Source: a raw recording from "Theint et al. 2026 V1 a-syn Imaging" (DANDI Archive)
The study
Lewy body dementias involve alpha-synuclein aggregates in cortical neurons and impaired visual perception. Thy1-jRGECO1a mice received alpha-synuclein pre-formed fibrils, which seed aggregates, or a control solution in primary visual cortex (V1), and were imaged awake through a cranial window over following months.

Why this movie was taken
It is one of many recordings of spontaneous or visually evoked activity, not chosen for what it shows. This awake, head-fixed mouse was filmed in upper V1 3 months after injection; which injection is not stated. Left: jRGECO1a fluorescence, brighter when neurons and their processes fire; it does not report aggregates. Right: same field, rise above each pixel's 30th percentile in this clip (dF/F, black 0%, white +74%); faint flickering grain is photon noise. By protocol, gratings in one of 8 directions drifted for 1 s, with 3 s of gray between; onsets and directions are not in the file. The clip is 59.6 s from a longer recording: 150 frames, each averaging 4 raw frames (10 per s), so about 0.4 s apart. Pixels 1.1 µm. Frames were rigidly aligned and smoothed; motion in depth and bleaching are uncorrected. The view may be rotated or mirrored.

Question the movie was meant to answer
Which V1 neurons, if any, change in fluorescence while gratings are shown, when, and how strongly?

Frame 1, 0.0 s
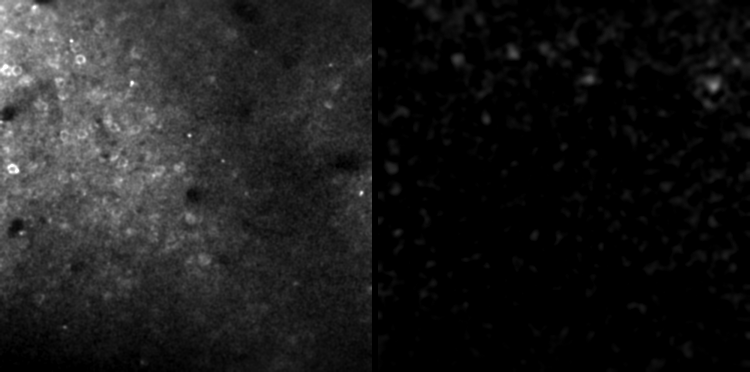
This is a patch of upper visual cortex in an awake mouse, where excitatory pyramidal neurons, the main cells labelled by Thy1 lines, sit in a felt of dendrites and axons. When a neuron fires, calcium enters through voltage-gated channels and binds jRGECO1a, which brightens within tens of milliseconds and fades over several hundred as calcium is pumped out, so at 0.4 s per frame a brief burst should last only a frame or two. In healthy mouse V1, many neurons prefer particular grating directions, so each grating should recruit a sparse, changing subset; the recording asks which cells respond, and how strongly.

Several somata appear as rings because the sensor is largely kept out of the nucleus, and the haze between them is neuropil. Dark gaps are probably blood vessels. Steadily bright rings need not be active: high expression or raised resting calcium would look the same, and tiny bright dots may be sensor accumulated in lysosomes.

At this moment the population is mostly quiet. Most of the field sits near its own baseline, with modest rises in a few soma-sized spots, the clearest far from the brightly labelled cells. With no stimulus times, these could be spontaneous, evoked or the tail of earlier firing.

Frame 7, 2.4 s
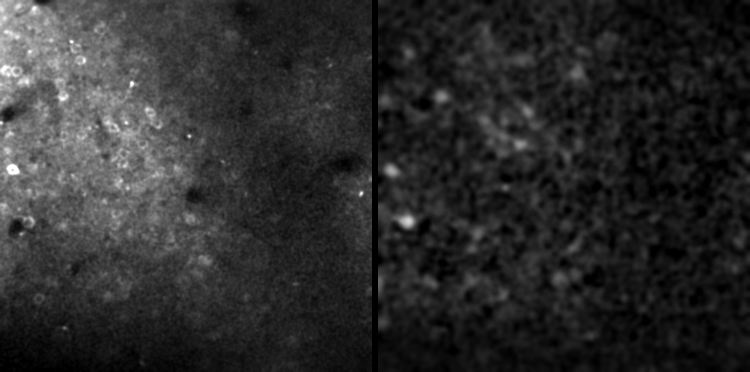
The local network moves from a lull into sparse, turn-taking firing. By 0.8 s almost every cell and the neuropil are at or below baseline. A drop that uniform, reaching even dim tissue, could be shared quiet but also a small depth shift or brightness change.

One pyramidal soma then begins to rise at 1.2 s, peaks near the top of the scale at 1.6 s and has largely faded by 2.0 s, as expected for a short spike burst followed by calcium clearance. An immediate neighbour is elevated at 2.0 s, along with several scattered somata. By 2.4 s the active set has changed again: a ring-shaped cell beside a probable vessel is now strongest, and the brightest resting ring also rises, so that cell is active as well as brightly labelled.

The neuropil lifts during the last two frames, suggesting broader synaptic drive. A grating could cause this, but so could arousal or movement.

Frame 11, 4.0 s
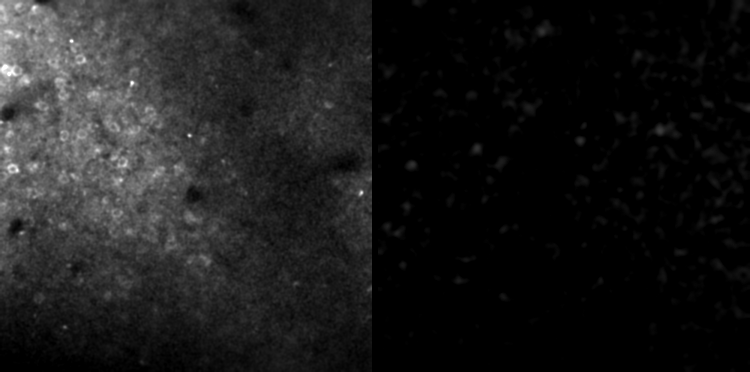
The active set turns over again, with a lull between two groups of firing cells. The ring-shaped cell beside the probable vessel and the brightest resting ring fade through 2.8 s and are close to baseline by 3.2 s, consistent with calcium clearance after a burst.

At 3.6 s a different handful of somata rises abruptly: one near the top of the scale, one close to the brightest ring, an adjacent pair and a few weaker cells. By 4.0 s only faint remnants remain. Such brief, nearly simultaneous rises suggest short spike bursts under shared input, possibly a grating, though spontaneous co-firing would look the same.

The field-wide lift at 2.4 s vanished within one frame, even in dim tissue, so my synaptic-drive reading was probably too strong. Some resting rings have also faded while others have sharpened, suggesting that the brain moved in depth, which may exaggerate the rises and falls of individual cells.

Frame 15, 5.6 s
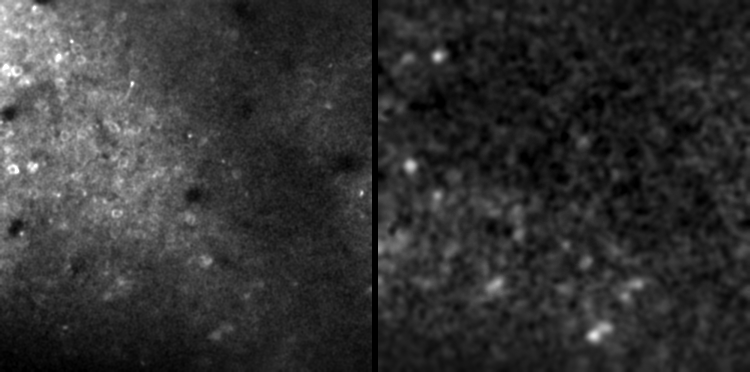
The local network comes out of its lull through a succession of small groups of firing neurons. It stays nearly silent at 4.4 s. One soma at the edge of the field then flares at 4.8 s and is almost gone by 5.2 s, when the neuron beside the brightest resting ring rises strongly, along with an arc of four soma-sized spots. The arc is gone by 5.6 s, but that neuron stays bright, so it probably fired a longer or repeated burst. It appears to be the cell that left a faint remnant at 4.0 s, which would make this its second burst within about 2 s.

At 5.6 s new somata light up, including a close pair, and the neuropil lifts more in the lower-left half than elsewhere, which could reflect local synaptic drive or a tilt of the brain. Many resting rings blur at the same moment while a thin process sharpens, so depth motion probably contributes to the newest rises. A grating response remains possible but unproven.

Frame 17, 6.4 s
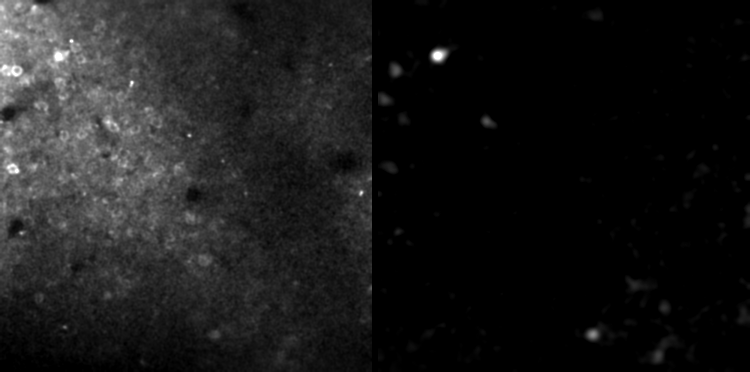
One pyramidal neuron climbs through a sustained burst while most of its neighbours fall silent. This upper-left soma, already raised at 5.6 s, brightens at 6.0 s and again at 6.4 s, reaching the top of the scale. Calcium is therefore probably entering through repeated spiking faster than the cell clears it. Because it rises as the surrounding signal falls, shared brightness cannot explain it, and genuine firing is the best reading. A duration of at least 0.8 s would suit a 1 s grating, but also a spontaneous burst.

The close pair stays active at 6.0 s; by 6.4 s only one of its cells clearly remains, weaker. The neuron beside the brightest resting ring is back near baseline by 6.0 s.

The neuropil lift disappears by 6.4 s, dropping to baseline or below almost everywhere as resting rings change sharpness again. Depth motion or a brightness change now seems likelier than the local synaptic drive I suggested at 5.6 s, though shared quiet could contribute.

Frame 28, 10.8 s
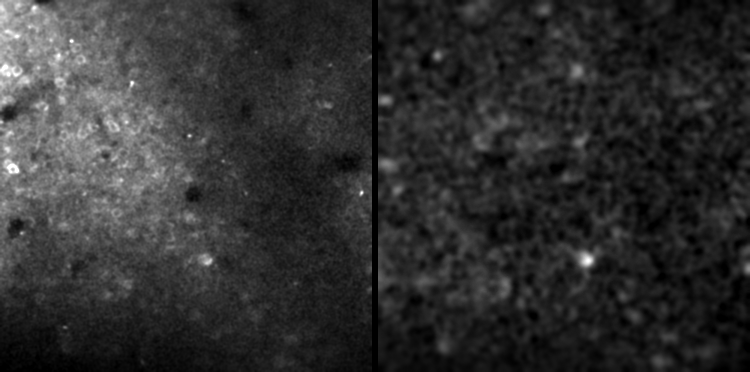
The brightest resting ring becomes the leading active cell, and firing then passes on in brief bursts before a lull. The upper-left soma is still at the top of the scale at 6.8 s, when the brightest ring also becomes strong. The soma has mostly faded by 7.2 s, so its spiking slowed and calcium was cleared. The ring reaches the top of the scale at 7.6 s and is still partly raised at 8.0 s. That is more than a second of activity with little field-wide lift at its peak, so repeated spiking is likely.

At 8.0 s two widely separated somata become strongly active, one showing a crisp cytoplasmic ring; both are near baseline by 8.8 s. The other had also flared at 3.6 s. Such a return after 4.4 s is close to the grating cycle, but one repeat proves nothing. Their joint rise could reflect shared visual input or spontaneous co-firing. Only weaker, scattered signals follow, and the field is almost silent at 10.0 s.

A soma below the central vessel, faintly raised at 10.0 s, is the strongest cell by 10.8 s. It stands well above its surroundings, so firing is likely. The accompanying field-wide lift also reaches dim tissue, and like the one at 8.0 s it is better explained by depth motion or a brightness change than by synaptic drive.

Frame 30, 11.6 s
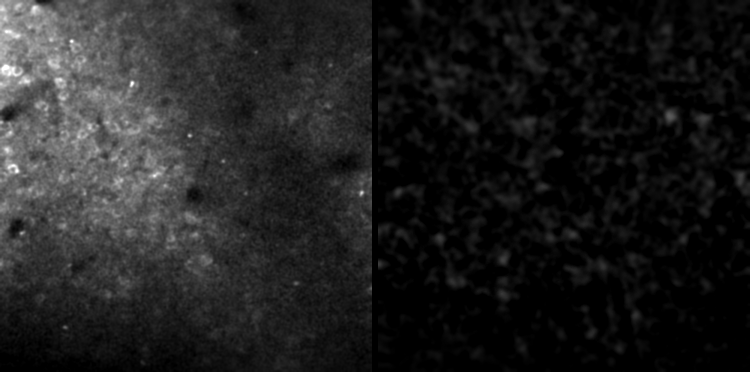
The network passes from one active cell to a small group and back to near silence within 0.8 s. The soma below the central vessel has lost most of its signal by 11.2 s and is near baseline at 11.6 s. That fits a short spike burst followed by calcium clearance, although the concurrent field-wide drop probably makes the decay look steeper.

At 11.2 s two neighbouring spots beside the central vessel rise, with a weaker one nearby, while a cell next to the brightest resting ring, already faintly raised at 10.8 s, strengthens. They brighten as their surroundings dim, so shared brightness cannot explain them and brief firing is likely. Their joint timing could reflect a grating or spontaneous co-firing.

By 11.6 s these cells too have faded, leaving one weak soma far from the brightly labelled group. Even dim tissue falls and several resting rings blur, again favouring depth motion over purely neuronal quiet; weak activity could be hidden.

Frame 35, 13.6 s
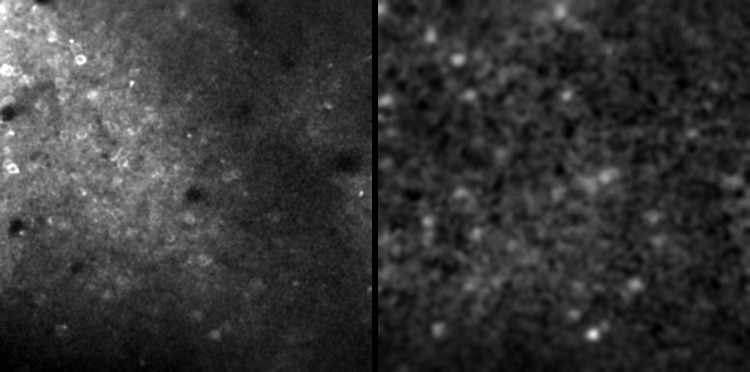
A scattered group of pyramidal neurons fires together, and it largely repeats the group that fired about 6 s earlier. At 12.0 s two neighbouring somata in the brightly labelled corner and two in the dim lower tissue rise abruptly, several reaching the top of the scale. One corner cell is the soma that burst from 5.6 to 6.8 s, and the two lower cells also rose at 6.0 s, the lowest of them as part of the close pair. The group stays distinct as the surroundings return to baseline at 12.4–12.8 s, so shared brightness cannot explain it.

Their time courses then diverge. The newly active corner cell fades by 12.8 s, while its partner stays strong until then but is nearly gone at 13.2 s. The lowest cell remains bright through 13.2 s, with a faint extension that could be a dendrite or a neighbour, and weakens by 13.6 s. In Thy1-jRGECO1a lines the signal halves within about 0.2 s of the last visual response peak (PMC6181368), so such persistence implies repeated spiking.

The duration would suit a 1 s grating. However, a return after about 6 s does not match gratings 4 s apart, so these cells may instead form a subset that tends to fire together.

At 13.6 s many weak spots appear with a field-wide lift, while a different corner ring sharpens; depth motion probably contributes, so these are less secure.

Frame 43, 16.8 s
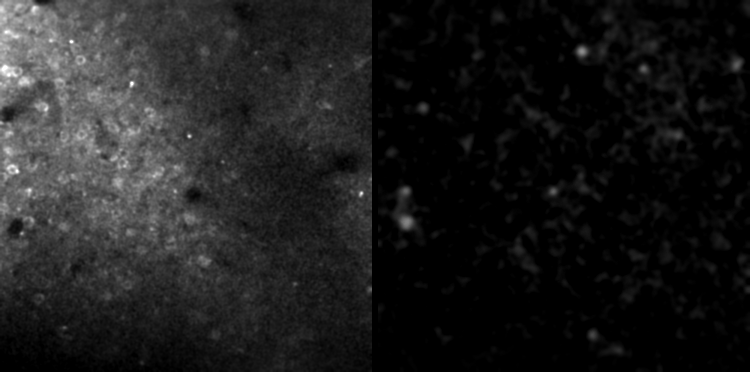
Firing passes from a brief, very strong burst to several longer or repeated ones, then the field falls almost silent. A soma beside the central vessel, weakly raised at 13.6 s, leaps beyond the top of the scale at 14.0 s, is still strong at 14.4 s and is near baseline by 14.8 s. It far exceeds the accompanying field-wide lift, the largest so far at about 20–30%, so a strong spike burst is likely.

The lowest cell dips at 14.0 s and is strong again from 14.4 to 15.2 s, weakening at 15.6 s. With gratings starting 4 s apart, rises at 12.0 and 14.4 s cannot both be onset responses, which weakens the grating reading of its activity. The extension seen earlier may be a neighbouring soma, since a distinct second spot appears there at 14.4–14.8 s.

Two cells near the brightest resting ring become active at 15.2 s. One stays strong at 15.6 s, drops at 16.0 s and rises again at 16.4 s, suggesting two separate bursts. At 16.0 s a ring-shaped cell nearer the corner and a soma at the edge of the bright tissue, already active at 14.0–14.4 s, also rise strongly. At 16.8 s nearly everything drops as some rings fade and others appear, so depth motion probably exaggerates the silence.

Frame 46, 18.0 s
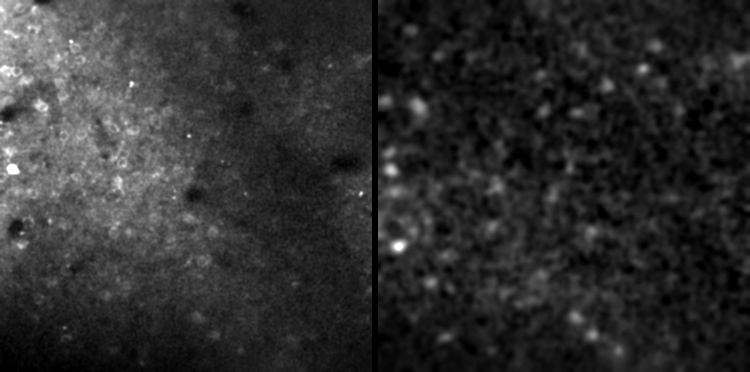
The brightest resting ring fires again while the network around it stays almost silent. This neuron, which had already burst around 2.4 s and 6.8–8.0 s, rises modestly at 17.2 s and is strongest at 18.0 s. At 17.2 and 17.6 s its surroundings sit at or below baseline, so shared brightness cannot explain its rise, and repeated spiking probably keeps its calcium high. The active cell near it at 16.8 s fades by 17.6 s, as does a distant soma in the dim upper tissue, consistent with calcium clearance. At least 0.8 s of activity would suit a grating, but one isolated cell could equally be firing spontaneously.

At 18.0 s a soma at the edge of the dark, probably vascular gap below that ring jumps to the top of the scale, far above the accompanying lift, making a strong burst likely. Many weaker spots, including a short row in the dim lower tissue, appear with that lift. Because it spans dim and bright regions alike, depth motion or a brightness change probably contributes, so only the stronger cells are convincing.

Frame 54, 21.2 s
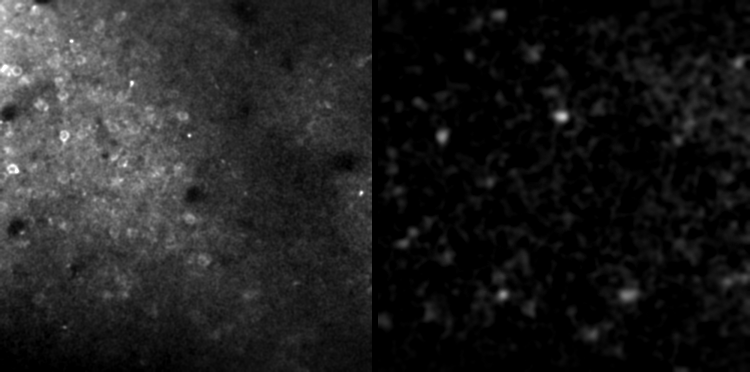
The brightest resting ring finishes its long burst as cells of the group that fired at 12.0 s return, and the network then goes quiet before other neurons take over. The ring stays at the top of the scale at 18.4–18.8 s, more than a second after it began rising, so repeated spiking probably kept adding calcium; only a weak signal remains at 19.2 s. At 18.4 s both corner cells and the lowest cell rise with it, and one corner cell stays strong through 19.2 s. These three cells were also active together at 12.0 s. Their return after about 6 s does not match gratings 4 s apart, which favours a co-active subset over a simple grating response. The soma beside the vascular gap has already faded by 18.4 s, consistent with a shorter burst. The field-wide lift is gone by 19.2 s, again pointing to depth motion or a brightness change.

After a lull at 19.6 s, three somata in the bright tissue rise together at 20.0 s, a possible grating response or spontaneous co-firing. One, a crisp ring, stays raised in every frame through 21.2 s. At 21.2 s a soma at the far edge of the bright tissue also fires against quiet surroundings.

In the dim lower tissue, the lowest cell stays raised through 20.8 s. That outlasts a 1 s grating, suggesting continued spiking or a depth shift.

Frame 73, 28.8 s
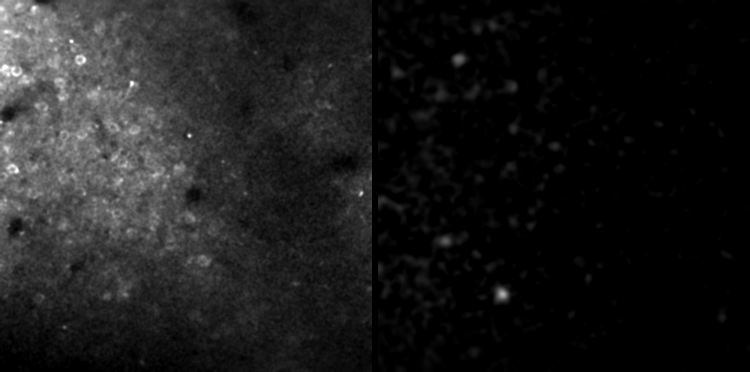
Firing keeps passing between neurons, but one soma in the dim lower tissue returns repeatedly. It is raised at 21.2 s, indistinct at 22.4 s, strong at 24.0–24.4 s, weak at 25.2 s, strong at 26.4 s and strongest at 28.0 s, and it is still raised at 28.8 s. At 28.8 s its surroundings are at or below baseline, so this signal probably reflects renewed spiking rather than shared brightness. Peaks at 24.0 and 28.0 s match the grating cycle, but the one at 26.4 s does not.

Two ring-shaped pyramidal cells in the bright tissue flare strongly, one at 22.4 s and the other from 26.0 to 26.4 s, at the top of the scale. The first is brief. The second has lost about half its signal at 26.8 s and most of the rest at 27.2 s, as expected once spiking stops. Their onsets are 3.6 s apart and involve different cells, so this says little about gratings.

The lowest cell builds again from 22.8 s, peaks at 23.2–23.6 s, when a neighbour joins it, and has faded by 24.8 s. Another lower soma flares alone at 22.0 s. A corner ring that is raised at 28.0–28.4 s and remains sharp at 28.8 s is less secure, because depth motion may contribute.

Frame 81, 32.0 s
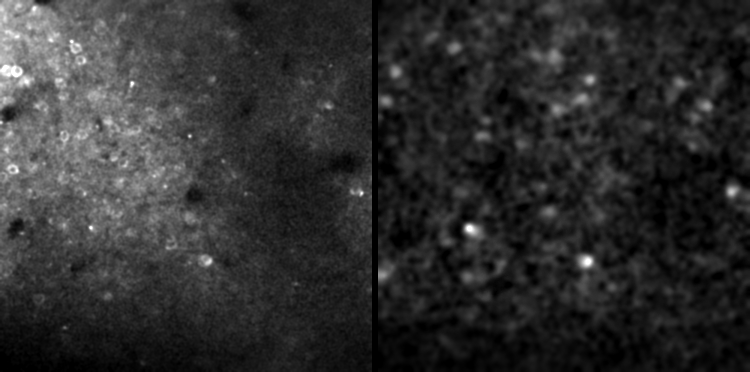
The network drops into a lull and then recruits a scattered group of neurons, led by one strong pyramidal cell. The recurrent lower soma loses almost all its signal by 29.2 s, even as the field lifts slightly. In Thy1-jRGECO1a lines the signal halves within about 0.2 s of the last visual response peak (PMC6181368), so a loss this abrupt is what calcium clearance should produce once spiking stops; no focus shift is needed, although one could add to it.

At 30.0 s a soma in the dim tissue beyond the central vessel flares, leaving only a faint remnant at 30.4 s, as expected for a brief burst. It is the cell that burst most strongly at 14.0 s. A ring-shaped cell at the lower border of the bright tissue, the soma below the central vessel that fired at 10.8 s, is faintly raised at 30.0–30.4 s, reaches the top of the scale at 31.6 s and stays there at 32.0 s. Its rise far exceeds the field-wide lift, so strong, probably repeated, spiking is likely.

The other strong spot, seen at 30.0 and 32.0 s, coincides with a tiny bright dot appearing, perhaps sensor-filled lysosomes entering focus rather than firing. Several weaker upper somata persist from 31.6 to 32.0 s, compatible with a grating or spontaneous co-firing.

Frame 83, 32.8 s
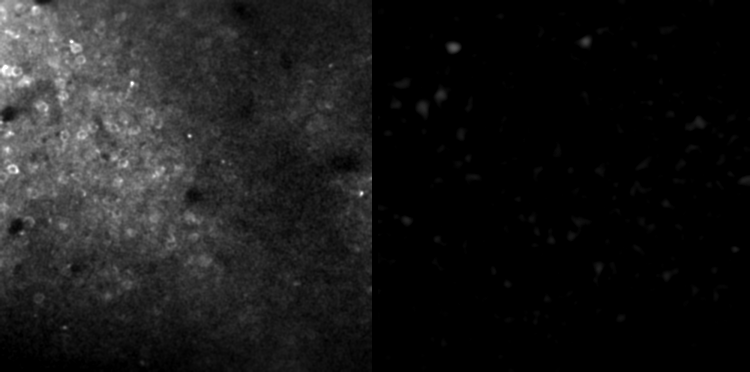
The network sinks from scattered firing into near silence, while one ring-shaped pyramidal cell high in the brightly labelled tissue keeps a calcium signal. This neuron, weakly raised at 32.0 s, brightens at 32.4 s and remains the clearest cell at 32.8 s. It rises as its surroundings fall, so shared brightness cannot explain it; a further spike burst with slow calcium clearance is likely. Another ring in the bright tissue flares only at 32.4 s, suggesting a shorter burst, and a soma in the dimmer upper tissue appears weakly at 32.8 s.

The strong lower-border cell loses most of its signal by 32.4 s and is near baseline at 32.8 s. Calcium clearance contributes, but its ring also blurs as other rings sharpen and even dim tissue drops, so depth motion probably exaggerates the silence. The spot with the tiny bright dot fades as that dot disappears, supporting a structure moving through focus rather than firing.

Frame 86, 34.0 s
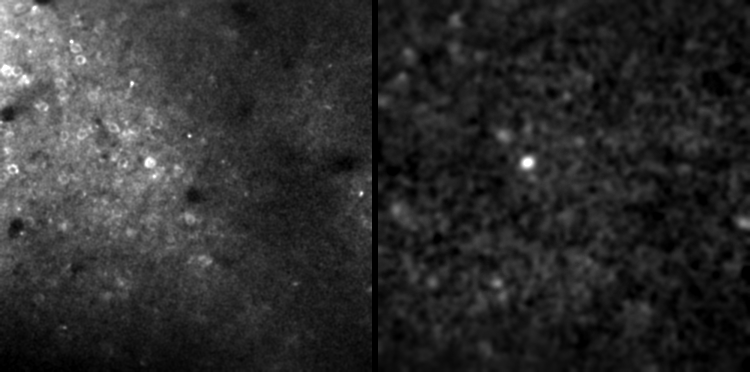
The network comes out of near silence through a scatter of weak, brief activity, and then one pyramidal cell fires hard. At 33.2 s a tight cluster at the edge of the bright tissue and several single somata rise. Two of the cluster's cells weaken but persist at 33.6 s and have mostly faded by 34.0 s, suggesting a few spikes followed by calcium clearance. The lower-border cell stands out weakly at 33.6 s. A stronger spot beyond the edge of the bright tissue lies where a soma-sized cell flared at 3.6 and 8.0 s, and a tiny bright dot close to it stays equally sharp throughout. Another brief burst is therefore more likely than a structure entering focus, although this signal is smaller and more dot-like than before.

At 34.0 s a soma in the bright tissue near the central vessel leaps from baseline to the top of the scale within one frame. Its whole cell body brightens, far beyond the field-wide lift, so an intense spike burst is likely, evoked or spontaneous.

The high ring-shaped cell is back near baseline by 33.2 s, but its ring dims as a neighbour sharpens, so depth motion may have hastened that loss.

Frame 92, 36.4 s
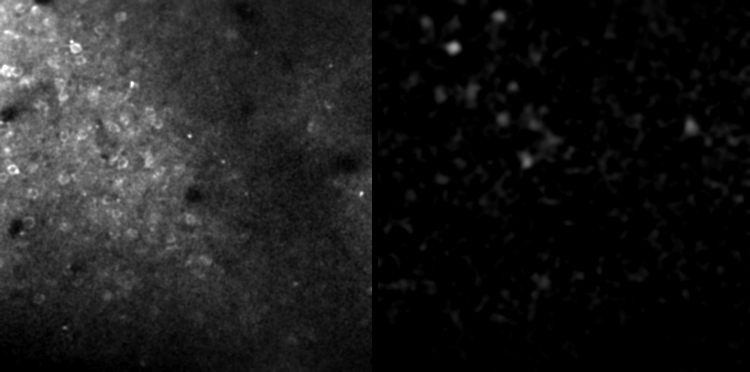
One pyramidal soma, the cell in the bright tissue near the central vessel, fires three separate bursts in 2 s. It reaches the top of the scale at 34.0, 34.8 and 36.0 s, about twice its resting brightness each time, and keeps roughly a third or less of that rise in the frame after each burst. Flares at 0.8 and 1.2 s intervals cannot each mark a new grating, so spontaneous bursting, or several bursts within and after one response, is likely.

The rapid losses fit calcium clearance: in Thy1-jRGECO1a lines the signal halves within about 0.2 s of the last visual response peak (PMC6181368). Small bright structures beside the cell stay visible while it switches on and off, and the field-wide lifts at 34.8 and 36.0 s are only a few percent. Movement in and out of focus is therefore an unlikely cause, though a small contribution cannot be excluded.

A neighbour joins strongly only at 34.8 s, with a weaker one beside it, suggesting brief co-firing.

A ring-shaped cell high in the bright tissue rises strongly at 36.0 s and stays raised at 36.4 s as its surroundings fall to or below baseline, so firing is likely there, although its ring also sharpens.

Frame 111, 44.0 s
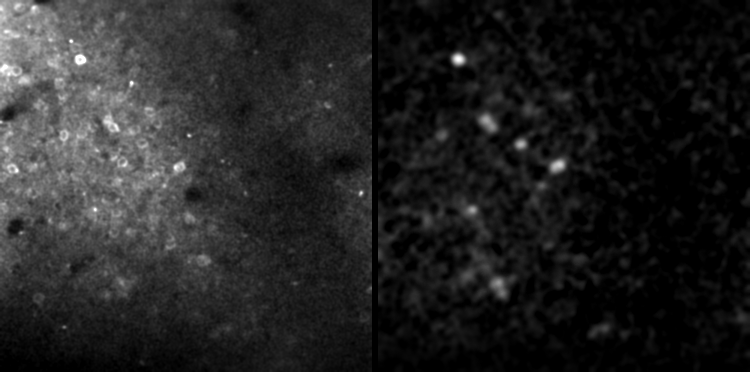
The network passes through a lull and then recruits one very active pyramidal neuron, flanked by two upper cells that fire in turn. At 38.8 s the lower-border cell flares; it declines only slowly through 40.0 s and rises again at 40.4 s, so it keeps spiking rather than simply clearing one burst. The near-vessel soma that flared at 34–36 s fires again at 40.0–40.4 s. Many modest spots at 40.0 s share a field-wide lift, so they are less secure.

By 41.6 s even the dimmest tissue falls below baseline. A loss that uniform suggests depth motion or a brightness change more than synchronized silence.

From 42.4 to 43.2 s a neuron in the middle of the bright tissue is strongly active, exceeding all others at 42.8 s. Its ring was already sharp at 38.8 s without being so bright, so focus alone is unlikely to explain this and intense spiking is likely. The upper-left corner soma of the 12.0 s group fires with it at 42.4 s, with the lowest cell faintly raised. As that soma fades, the ring beside it takes over and stays strong from 43.2 to 44.0 s. At 44.0 s a weaker signal spans the middle cell and its neighbour, and a soma at the edge of the central vessel also rises. Shared visual input or spontaneous co-firing could explain this group.

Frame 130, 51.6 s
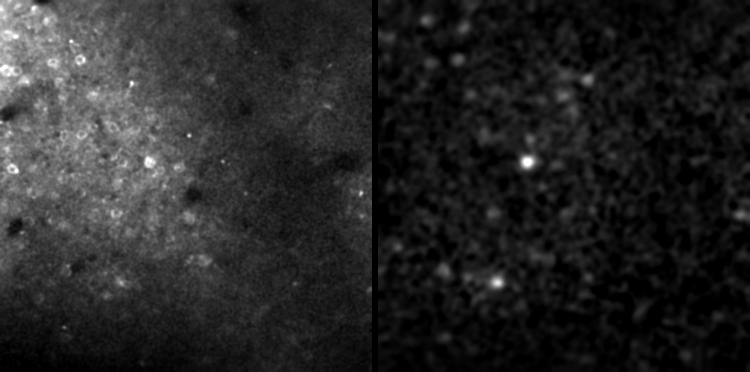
Separate pyramidal neurons around the central vessel fire in turn, between deep lulls. The group active at 44.0 s has nearly all faded by 45.2 s. At 46.4 s the middle pair of the bright tissue rises again, with the soma that flared three times at 34–36 s. By 48.0 s these are quiet and an adjacent soma exceeds the top of the scale, with faint extensions that are probably dendrites; its whole body brightens far beyond its surroundings, so intense spiking is likely. At 49.6–50.0 s two further cells at the edge of the vessel take over, the second strongly, although a field-wide lift accompanies them. The near-vessel soma flares again at 51.2–51.6 s, more strongly, alongside a lower soma also active at 44.0 s.

The upper ring, strong at 43.2–44.0 s, is near baseline from 45.6 to 47.6 s and flares again at 48.0 s. That interval of 4 to 4.8 s is compatible with the grating cycle, which makes this ring a better grating candidate than the near-vessel soma, whose flares keep no such rhythm.

At 49.2 and 50.4 s only isolated cells stand out. Even dim tissue is at or below baseline at 49.2 s, so depth motion or a brightness change may deepen this silence.

